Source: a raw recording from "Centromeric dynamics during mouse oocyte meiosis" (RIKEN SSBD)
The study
A collection of confocal time-lapses of mouse oocytes in meiosis, concerning SUMO, PIAS ligases, Sgo2 and PP2A at centromeres, and centromeric cohesion.

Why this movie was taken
It is one of several recordings of oocytes expressing mEGFP-PIAS1(dn), the dominant-negative C350S form of this SUMO ligase; others in the set express mEGFP-PIAS1. It was not chosen for what it shows and may be uneventful. Left panel: fluorescence, a maximum projection of 10 planes 2.7 µm apart, with the fusion in green and H2B-mCherry (chromosomes) in magenta. Depth is lost, so objects at different heights overlap. Right panel: transmitted light, middle plane only. Scale 0.094 µm per pixel, field 30 µm, so only part of the oocyte may be in view. 105 frames, about 9.46 min apart, from 0 to 983.3 min; the stage at the first frame is not recorded and no treatment time is given. Images are smoothed, gamma 0.8, with one fixed contrast per channel for this movie alone, so a weak channel can show mostly background. Bleaching is uncorrected. Whole-field jumps are probably microscope re-centring. Two frames are missing and black.
Question the movie was meant to answer (inferred from the record): where is mEGFP-PIAS1(dn) in the oocyte over time, and how do the chromosomes behave while it is expressed?

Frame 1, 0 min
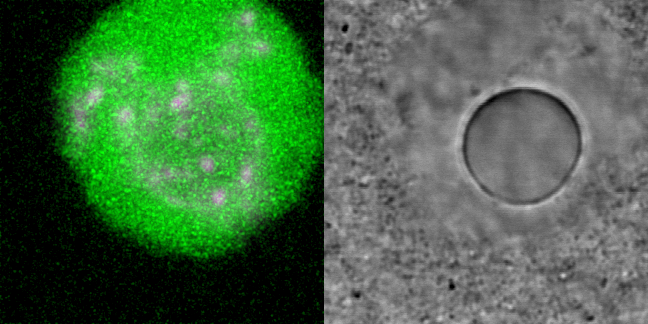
This is a mouse oocyte still held in prophase I, with its nucleus, the germinal vesicle, intact. Transmitted light shows one large, smooth nucleolus about 11 µm across, surrounded by clear nucleoplasm and then granular cytoplasm. mEGFP-PIAS1(dn) fills a nucleus roughly 25 µm wide and is near background in the cytoplasm, so the envelope is still separating the two compartments and the fusion is being imported or retained. Its signal is weaker over the nucleolus, which probably largely excludes it.

H2B-mCherry marks chromatin as scattered clumps, some at the nuclear edge, with a faint rim around the nucleolus. The clumps are probably condensed parts of bivalents, perhaps pericentromeric heterochromatin, but no centromere marker is present to confirm this. The fusion shows no clear enrichment on them.

In other work, PIAS1 promotes the attachment of SUMO to nuclear and chromatin proteins. The C350S mutant lacks ligase activity and may compete with the native enzyme. When CDK1 activity rises, oocytes normally dismantle the envelope, condense their bivalents, build a spindle and separate homologues, while Sgo2 and PP2A protect centromeric cohesion for meiosis II. The recording can test where the mutant goes after envelope breakdown and how chromosomes behave in its presence; without a control here, it cannot assign causes.

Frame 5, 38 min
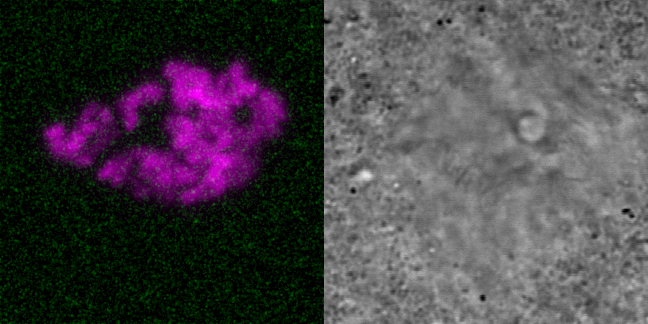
The oocyte resumes meiosis and breaks down its germinal vesicle, almost certainly driven by rising CDK1 activity. The nuclear outline becomes lobed by 9 min, but until 19 min the envelope still holds mEGFP-PIAS1(dn), at roughly 50 times its cytoplasmic level. By 28 min most of the fusion is still nuclear, yet the envelope is already leaking: cytoplasmic signal has doubled, about halfway to its level after breakdown. The nucleolus shrinks from about 11 to 7 µm in that same interval, so nucleolar disassembly and loss of the barrier begin together as far as this sampling can tell.

By 38 min the fusion has left the nuclear region and only weak, diffuse signal remains, with no enrichment on chromosomes. Spreading from a 25 µm nucleus through an oocyte typically near 80 µm wide would dilute it about 30-fold; the small rise in the cytoplasm is close to that expectation, so degradation need not be invoked. A small round body about 2.5 µm across is probably the nucleolar remnant.

Chromatin first thickens around the shrinking nucleolus and at the nuclear edge, then gathers into a loose cluster of thick, bright chromosomes. Condensation probably accounts for much of the brighter H2B-mCherry. Individual bivalents are mostly unresolved, and no metaphase plate has formed.

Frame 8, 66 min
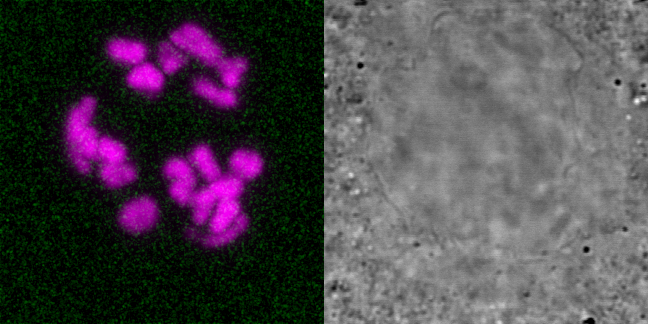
The oocyte is now in early prometaphase, and its chromosomes separate from one another and spread outward. At 38 min they form a tangled mass about 22 by 14 µm. By 57 min they lie in separate groups, and at 66 min many compact, smooth-edged bodies 2.5–4 µm long, probably bivalents, surround a chromatin-poor centre. Their brighter H2B-mCherry fits continued condensation, probably condensin-driven.

In other mouse oocytes, microtubules assemble into a central ball after envelope breakdown and carry chromosomes to its surface before bipolarity. That probably explains this outward move, although microtubules are unlabelled and the projection cannot separate a ring from a shell. Around the chromosomes, an organelle-poor zone about 20 µm across becomes bounded by thin lines, perhaps ER or envelope remnants.

The nucleolar remnant shrinks by 47 min and is no longer evident in the middle plane thereafter, so it has dissolved or left focus. mEGFP-PIAS1(dn) remains near background, with no detectable chromosomal enrichment. Early individualisation proceeds despite its expression.

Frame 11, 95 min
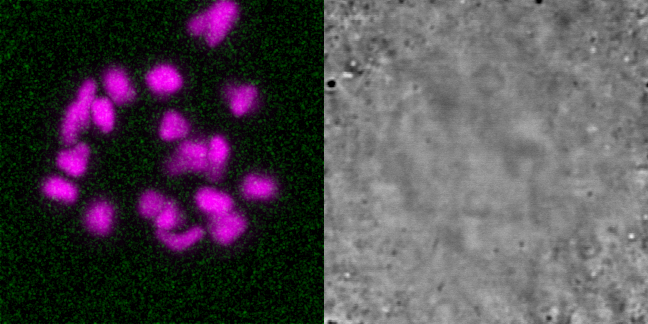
The oocyte remains in prometaphase, and its chromosomes continue to separate into individual bodies. By 95 min about 17–19 compact bodies can be distinguished, close to the 20 bivalents of a mouse oocyte given overlap in the projection, so homologues probably remain paired. The group widens modestly, from about 19 to 22 µm, and one body, perhaps two bivalents, moves outward to the field edge.

Movement is not purely radial. By 85 min some bivalents from the upper group form a chain across the formerly open centre, leaving a smaller chromosome-poor space bordered by a loop. They may be sliding over a microtubule ball as its surface reorganises, though overlap at different depths could give the same picture. No shared axis or plate indicates bipolarity yet.

The thin boundary lines fade by 85 min, consistent with dispersal of envelope or ER remnants, or loss of focus. mEGFP-PIAS1(dn) remains near background, with no chromosomal enrichment.

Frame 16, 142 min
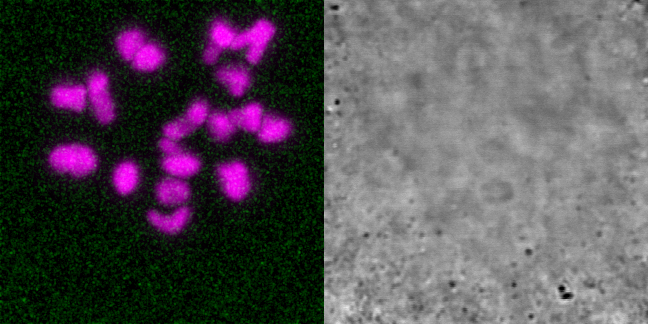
The oocyte stays in prometaphase, with its bivalents rearranging rather than congressing. They still spread over about 22 µm, and none share an axis or plate. Neighbours repeatedly pair and part: bivalents at one edge separate by 132 min, while by 142 min others form a bent chain through the middle and the open centre loses its closed border. A microtubule ball that is still reorganising probably carries them.

The outlying V-shaped body moves slightly closer to the group and is linked to it in projection by 142 min. A crescent-shaped bivalent about 3.5 µm wide keeps its form throughout, with no visible sign of homologue separation.

Faint ovals in transmitted light coincide with bivalents near opposite edges of the group at several times, whereas those projected inside are mostly not seen in that plane. This modestly favours a shell over a flat ring.

mEGFP-PIAS1(dn) remains near background. About 105 min after envelope breakdown, lack of a plate is not evidence of delay.

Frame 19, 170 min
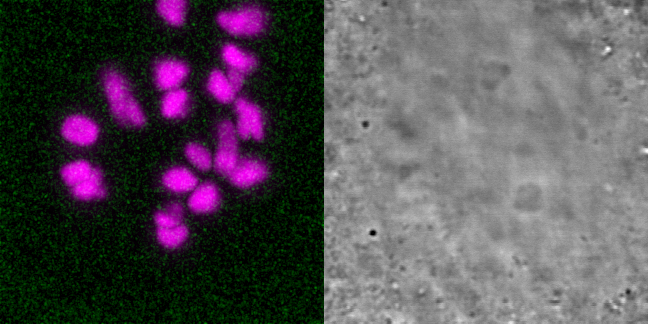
The oocyte remains in prometaphase, and its bivalents are still moving over one another without forming a plate. The central chain has broken into separate bodies by 151 min, and different neighbours touch in projection by 161 and 170 min, so the chain was a transient arrangement.

Between 161 and 170 min the bivalent group changes shape more abruptly. Two or more bodies move outward by 3–4 µm to the field edge while the opposite flank moves inward, so the group lengthens from about 20 to at least 23 µm and narrows from about 22 to 19 µm. Their opposing movements rule out simple re-centring. The microtubule ball may be starting to elongate toward bipolarity, but rotation of an uneven group could look similar.

One body is 6–7 µm long at 151 and 170 min, perhaps a bivalent being stretched or tilting into view. The crescent-shaped body becomes compact, probably by turning.

Two transmitted-light ovals now match bivalents inside the group's outline, weakening my earlier shell argument. mEGFP-PIAS1(dn) stays near background.

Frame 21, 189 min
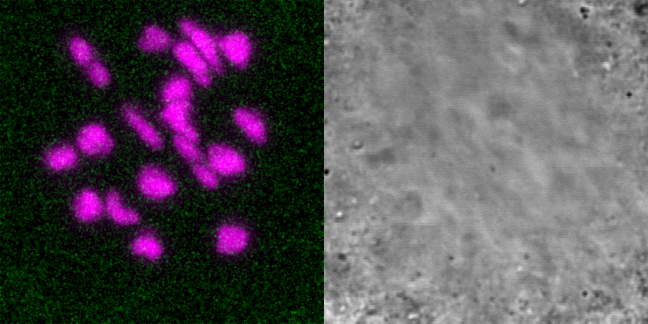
The oocyte is probably making its spindle bipolar, because many bivalents now seem to be pulled along one common direction. At 170 min most were compact; by 180 min several are slender, and by 189 min at least six, in different parts of the group, lie roughly parallel on one oblique axis, some 5–6 µm long and about 1.5 µm wide. Rotation of the whole group would not easily explain such shared stretching. Faint streaks and the granule-poor zone in transmitted light run roughly the same way, perhaps because of spindle microtubules.

In other mouse oocytes, opposing pulls stretch bivalents like this before stable biorientation. Rounder bodies may be unstretched or seen end-on. About 18–19 bodies, one bilobed, suggest that homologues remain joined, and they form no plate.

The long body at 170 min resolves into two, so it was probably overlapping bivalents rather than one stretched bivalent. The group's earlier lengthening did not continue and was a poor guide to the spindle axis. mEGFP-PIAS1(dn) remains near background.

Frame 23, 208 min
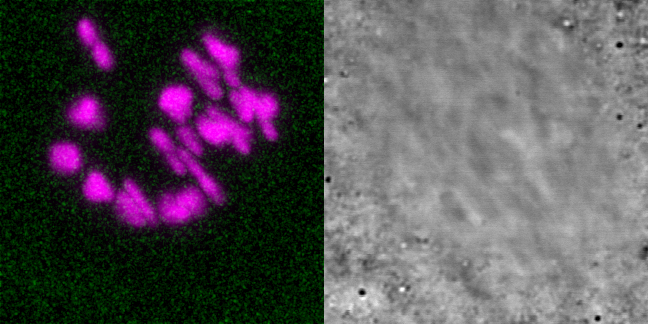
The oocyte begins congressing its bivalents on what is now more convincingly a bipolar spindle. Leaving aside one upper outlier, the group shortens along the direction of bivalent stretching from about 19 to 12 µm, while its breadth across that axis changes little (about 20 to 18 µm). The two bodies farthest toward one probable pole join the group between 199 and 208 min, moving about 3 µm relative to the others. Kinetochore motors and microtubules probably drive this, though neither is labelled.

Several bivalents remain slender and parallel, one perhaps 6 µm long, and clearer transmitted-light streaks share their direction, strengthening the spindle interpretation. The bivalents now form an open arc joined to a crowded flank. In other mouse oocytes, bivalents gather in an equatorial belt around the spindle before completing alignment, and a tilted belt could look like this.

The outlying bilobed bivalent lies along the axis but has not joined. Crowding prevents a reliable count, but no coordinated homologue separation is visible. mEGFP-PIAS1(dn) stays near background, so congression begins despite its expression.

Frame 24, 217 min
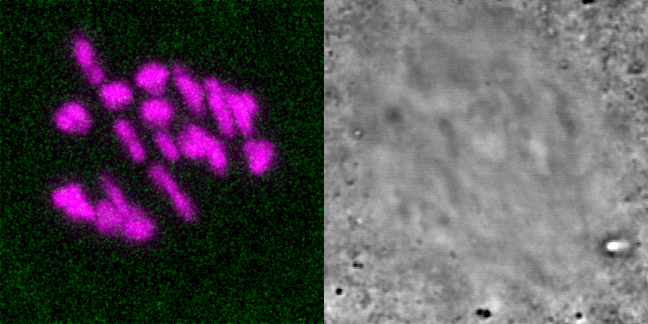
The oocyte is reorganising its bivalents on the probable spindle without congressing further overall: apart from the outlier, their centres still span about 12 µm along the stretch axis and 18 µm across it. The shortening seen by 208 min has therefore paused, while individual bivalents keep moving.

The outlying bilobed bivalent approaches the group by 1–1.5 µm, consistent with kinetochore-microtubule forces drawing it inward. The open arc breaks, leaving a gap of about 8 µm between neighbours, and the crowded flank loosens. At least six slender bivalents remain roughly parallel, one still 6 µm long, so tension along a shared axis probably persists. Those on the formerly crowded flank lie some 10° more steeply, perhaps as spindle fibres reorient.

A tilted belt remains possible, but the broken arc weakens that reading. About 17–18 bodies suggest that homologues stay joined. mEGFP-PIAS1(dn) remains near background, without chromosomal enrichment.

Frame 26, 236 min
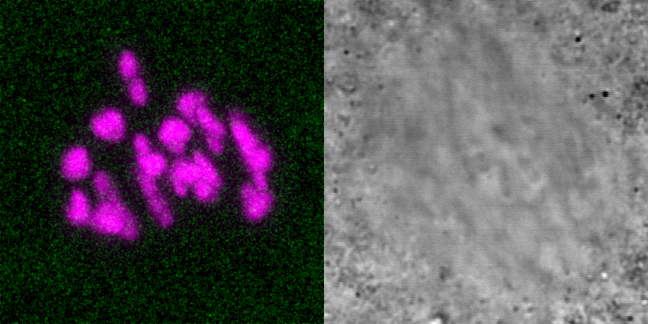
The oocyte remains in prometaphase and is probably turning its whole spindle, while individual bivalents still shift along it. Since 217 min the group has turned by roughly 20°: its top, flank and lower bivalents move in a consistent circular sense, and the stretched bivalents steepen by nearly as much. The bilobed outlier tilts the same way, though less. The steepening on one flank at 217 min may have been an early part of this. Some flank bivalents do not follow, so local reorientation also contributes.

Overall alignment has not advanced: the main group still measures about 12 by 17 µm. One rounded bivalent leaves the edge and appears to slide some 4–5 µm inward, consistent with motor-driven congression, though crowding makes its identity uncertain. Two slender bivalents line up end to end at 227 min and partly overlap by 236 min.

The outlier ends only about 1 µm closer. Its lobes now have a narrow waist, suggesting homologues pulled apart but probably still linked by a chiasma. mEGFP-PIAS1(dn) stays near background.

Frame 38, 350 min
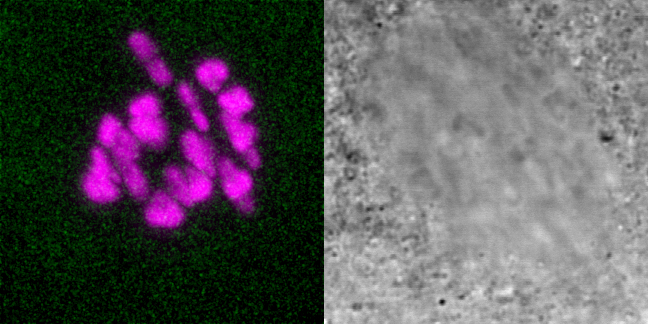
The oocyte narrows its bivalent group but still forms no metaphase plate, about 5.2 h after envelope breakdown. Leaving aside the outlier, bivalent centres span about 10.5 by 14.5 µm at 350 min, against 12 by 17 µm at 236 min, so most of the gathering is across the spindle axis rather than along it. Microtubules drawn into a tighter spindle could do this, though rotation in depth could contribute.

The earlier turn does not simply continue. The stretched bivalents swing back by about 10–15° by 274 min, and their shared axis then wavers without a sustained rotation, as if the spindle rocks. Slender bivalents, streaks and the granule-poor zone share that oblique direction, strengthening the bipolar-spindle reading.

The outlier moves to and fro: about 6 µm from the group's centre at 255 min, 8 µm at 274 min, 6 µm at 293 min, then 8–9 µm by 303 min and still there at 350 min. Its approaches are therefore not lasting congression. A rounded bivalent also sits near that pole side from 255 min, so attachments are probably still unbalanced. The outlier's halves stay close together, and no homologues visibly separate. mEGFP-PIAS1(dn) remains weak and diffuse, although its cytoplasmic signal has crept up by about three-quarters since envelope breakdown, perhaps through continued translation.

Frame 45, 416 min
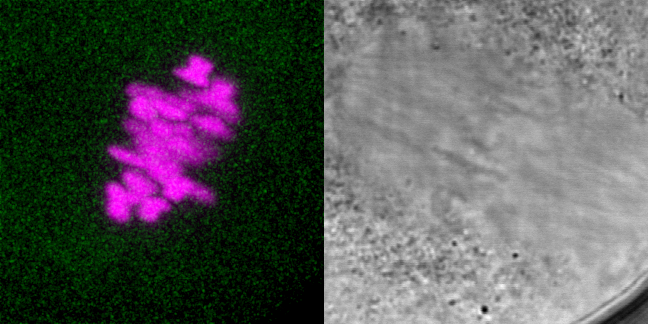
The oocyte now congresses its bivalents into a broad, early metaphase-like belt, about 6.3 h after envelope breakdown. Their centres span about 7 µm along the spindle axis, down from 10.5 µm at 350 min, while the breadth across it stays near 14 µm. The outlying bivalent joins first, by 369–378 min. Then, after 378 min, slender bivalents line up in parallel rows. This fits kinetochore microtubules and motors balancing attachments, though tilt in depth could contribute.

The spindle also turns: bivalents and increasingly clear transmitted-light fibres swing about 40° together, mostly after 378 min. The cortex comes into view, and its distance from the chromosomes falls from at least 22 to about 18 µm by 397 min. This may be early migration, which in other mouse oocytes depends on actin.

Some edge bivalents remain uneven, and no homologues visibly separate. Cytoplasmic mEGFP-PIAS1(dn) rises by about a third over this interval and clearly exceeds the level outside the oocyte. Steady autofluorescence would not explain the rise; continued translation could, with less overlying cytoplasm as the spindle nears the surface perhaps adding to it. The signal is slightly weaker, not stronger, over the chromosomes.

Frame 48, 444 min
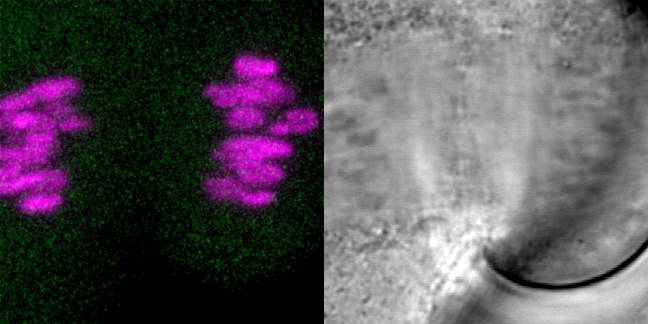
The oocyte completes its brief metaphase and enters anaphase I, separating homologues about 6.6–6.8 h after envelope breakdown. At 425 min the bivalents still form one uneven plate; by 444 min two chromosome sets lie about 20 µm apart, with no visible bridge or laggard between them, although the outer set is crowded and the other partly leaves the field. At 435 min the chromosomes fill a disc about 16 µm wide and spindle fibres vanish, so the spindle or oocyte has probably turned nearly end-on. The many small bodies, apparently over 20, suggest that separation had begun, with both sets overlapping in depth.

APC/C activation and separase cleavage of arm cohesin normally release homologues, while Sgo2–PP2A keeps sisters joined; sister cohesion cannot be judged here. A furrow cuts in near the spindle midzone and the cortex bulges around one set, so first polar body formation has begun. mEGFP-PIAS1(dn) shows no enrichment on chromosomes or midzone; its expression has not blocked homologue separation.

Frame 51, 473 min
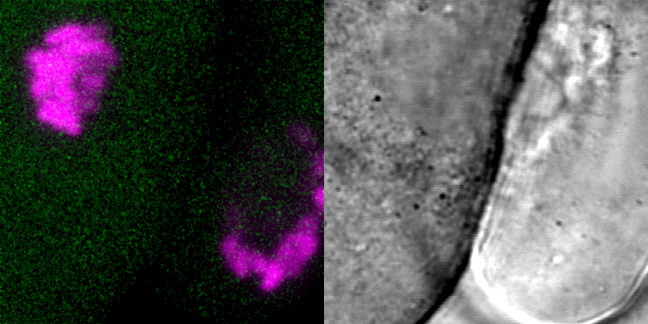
The oocyte cleaves off its first polar body, and the two chromosome sets then take different courses. By 454 min a boundary crosses the former spindle midzone in the middle plane, so most furrow ingression there takes less than one 9.5 min interval, presumably driven by an actomyosin ring. By 473 min it is darker and more continuous, beside a pale, folded strip that may include midbody remnants; final abscission cannot be judged. The sets stay roughly 22–24 µm apart, so anaphase elongation is nearly over.

The oocyte's set packs from separate rods into one mass about 8 by 10 µm by 473 min, as expected before meiosis II. The polar body's set instead opens from 463 min into a hollow, partial ring with a faint H2B-mCherry haze inside. mEGFP-PIAS1(dn) is not visibly concentrated there above the polar body's own weak cytoplasmic signal, whereas the germinal vesicle held it at roughly 50 times the cytoplasmic level. The polar body therefore gives no sign of a nucleus that imports the fusion. The oocyte's mass shows no enrichment either. Polar body extrusion thus proceeds despite the mutant's expression.

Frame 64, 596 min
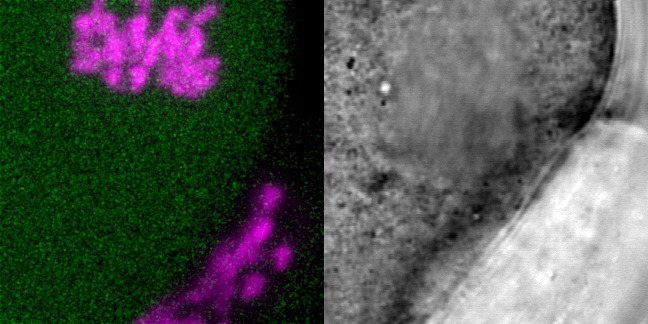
The oocyte passes directly into meiosis II, without visibly forming a nucleus, and rebuilds a spindle. Its chromosomes stay packed at 492 min, loosen into separate, often bilobed bodies by 529–558 min, then gather by 596 min into a band about 14 µm wide, partly outside the field. One outlier, about 4 µm from the others at 558 min, is no longer separate by 577 min, probably having congressed. The bilobed bodies fit sister chromatids still joined. A streaked, granule-poor zone is probably the new spindle, lying roughly parallel to the nearby cortex.

The set first retreats from the cortex facing the polar body, from about 6 to 14 µm by 511 min, then returns to within 4–7 µm. Actin-driven streaming may contribute, though rotation could too.

The polar body's chromosomes become a dimmer, uneven strip and still show no nucleus. The oocyte and polar body press together as the folded strip disappears. The polar body still holds weak mEGFP-PIAS1(dn) signal throughout its cytoplasm, so its membrane is intact.

In the oocyte mEGFP-PIAS1(dn) stays diffuse but grows steadily, to about 1.6 times its 473 min level, most simply through continued translation. It remains even across chromosomes and cytoplasm.

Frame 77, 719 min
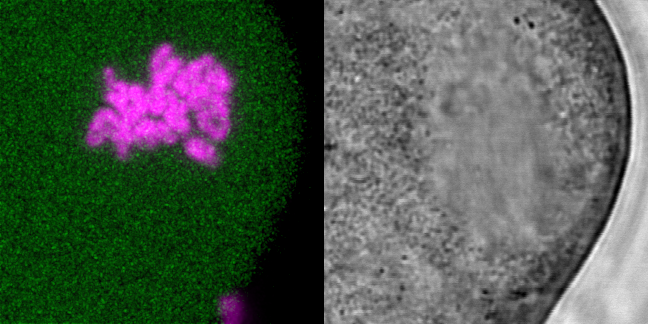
The oocyte keeps a metaphase II-like spindle while its polar body dies. Between 652 and 662 min the polar body loses all its mEGFP-PIAS1(dn) within one 9.5 min interval, falling to the level outside the cells, and its bright interior and outline fade in transmitted light. Its H2B-mCherry chromatin stays behind. A soluble protein lost so abruptly while chromatin remains means that the membrane has almost certainly ruptured. In mice polar bodies are destined for degeneration (PMC3179692), so this need not reflect the mutant. The oocyte flank that was flattened against the polar body was already rounding up before this.

The oocyte itself is unaffected and does not separate its sister chromatids, about 4.5 h after anaphase I. This fits the usual arrest, in which Emi2 restrains APC/C until fertilisation, though neither is visible here. Chromosomes stay in one band 13–14 µm across, with occasional arms or an edge chromosome protruding poleward. Its thickness varies up to about 11 µm, so alignment is either loose or seen tilted.

The spindle rocks rather than lying still. The band tilts one way at 615 min and the opposite way by 700 min, roughly 50° in all, and transmitted-light fibres shift in the same sense. Chromosomes remain 5–7 µm from the nearest cortex, perhaps held there by actin. Cytoplasmic mEGFP-PIAS1(dn) rises by a further fifth without chromosomal enrichment.

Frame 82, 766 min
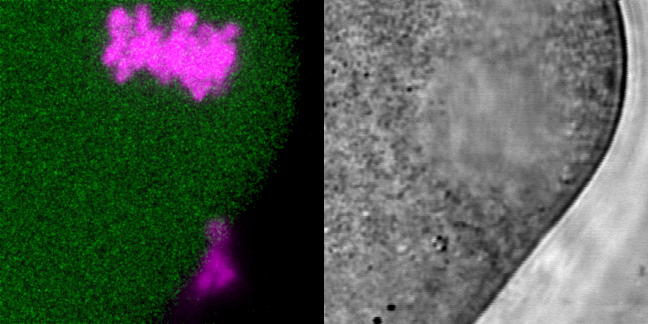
The oocyte tightens its metaphase II-like plate while sister chromatids still do not separate, nearly 5.5 h after anaphase I. The band thins along the spindle axis from about 11 to 7–8 µm and stays 12.5–13.5 µm wide. An edge chromosome juts poleward at 728 min, touches the band by 737 min and is absorbed by 747 min, as expected if kinetochore microtubules and motors balance its attachments. Rods then lie parallel to the spindle axis, so the earlier thickness probably combined loose alignment with tilt. Small bodies on the poleward face at 747–756 min may be chromatid arms; they do not move away.

The plate turns about 30° in one direction from 737 min, continuing the rocking, yet stays about 5–6 µm from the cortex. The ruptured polar body's chromatin comes 3–4 µm nearer by 756 min, then parts slightly. It remains a dim, blurred clump just outside the oocyte with no mEGFP-PIAS1(dn) signal around it, as expected of chromatin left in a lysed cell. In the oocyte mEGFP-PIAS1(dn) stays diffuse, without chromosomal enrichment.

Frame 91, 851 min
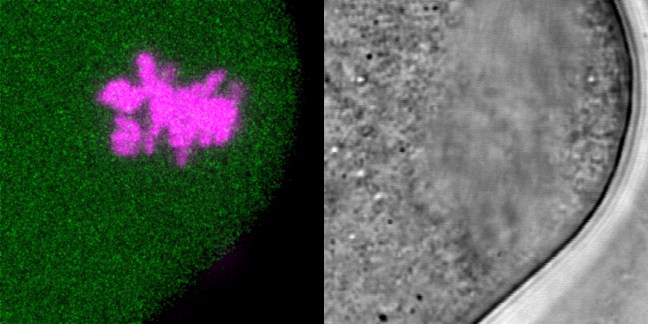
The oocyte holds its metaphase II-like arrest to 851 min, almost 7 h after anaphase I, but its chromosome alignment loosens late. The plate stays compact until 813 min, about 7–8 µm along the spindle axis and 13 µm wide. By 841 min arms jut from both faces, and by 851 min the thickness is about 10 µm. One edge of the plate forks, leaving a bilobed body beside the main mass on the side facing the polar body. Unbalanced kinetochore pulling could do this, but a tilted spindle would look similar, and the fibres are less distinct by then. No two sets form, so this is not anaphase; sister cohesion at individual centromeres cannot be judged.

The plate rocks only slightly but shifts about 5 µm along its own axis, mostly after 794 min, while staying about 4–5 µm from the nearest cortex. The spindle may slide beneath the cortex, or the oocyte may rotate. The polar body's chromatin fades in place and is almost gone by 851 min. With its membrane already ruptured, the chromatin may be degrading or dispersing, though drift out of the imaged depth is possible. mEGFP-PIAS1(dn) in the oocyte remains diffuse, without chromosomal enrichment.

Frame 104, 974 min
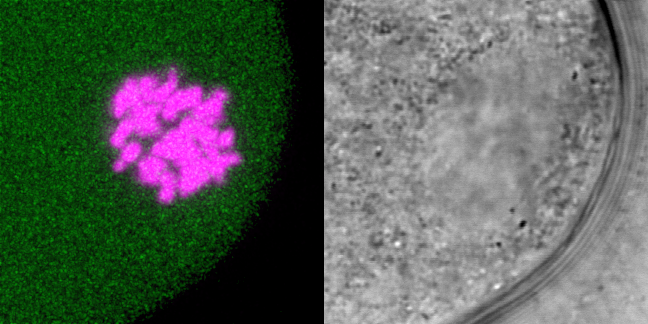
The oocyte keeps its metaphase II-like arrest almost 9 h after anaphase I, while its spindle probably tilts toward an end-on view. The bilobed edge body seen at 851 min is back in line by 870 min, when rods form a parallel row; that loosening was therefore largely transient or due to viewing angle. From 889 min the band broadens into a roughly round group about 12 by 12.5 µm, close to the plate's former width. Between 936 and 974 min the granule-poor zone becomes shorter and rounder, as expected of a spindle seen nearer its pole.

Plate loosening may contribute: oblique rods and a cleft appear from 936 min. The cleft does not widen into two departing sets, so this is not clear anaphase II, but premature separation of some sisters cannot be excluded.

Chromosomes stay about 3–5 µm from the cortex, and the ruptured polar body's chromatin is no longer visible. mEGFP-PIAS1(dn) remains diffuse, without clear chromosomal enrichment.

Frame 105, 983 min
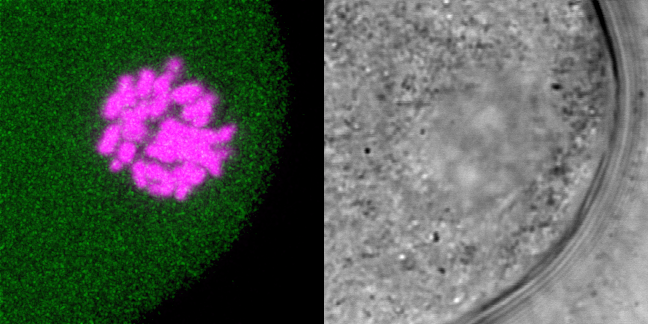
The oocyte is still in metaphase II-like arrest when the recording ends, about 9 h after anaphase I, and its chromosomes probably now present nearly face-on. The group keeps its size, about 12–13 µm each way, but its rim opens into more distinct rods and small bodies around a crowded inner mass. The earlier cleft now curves partly around that mass, and another gap opens on the opposite side. Such a rosette fits a plate viewed along its spindle axis better than two departing sets, and the granule-poor zone stays rounded. Some loosening is possible, and crowding still prevents judging whether individual sisters have separated early.

Chromosomes stay about 3–5 µm from the cortex, shifting only with it. mEGFP-PIAS1(dn) remains diffuse. Across the movie, it is nuclear before envelope breakdown, then dispersed without detectable chromosomal enrichment, and its cytoplasmic signal grows about fivefold while the oocyte completes meiosis I and holds in meiosis II; this oocyte alone cannot reveal subtler effects on timing or cohesion.

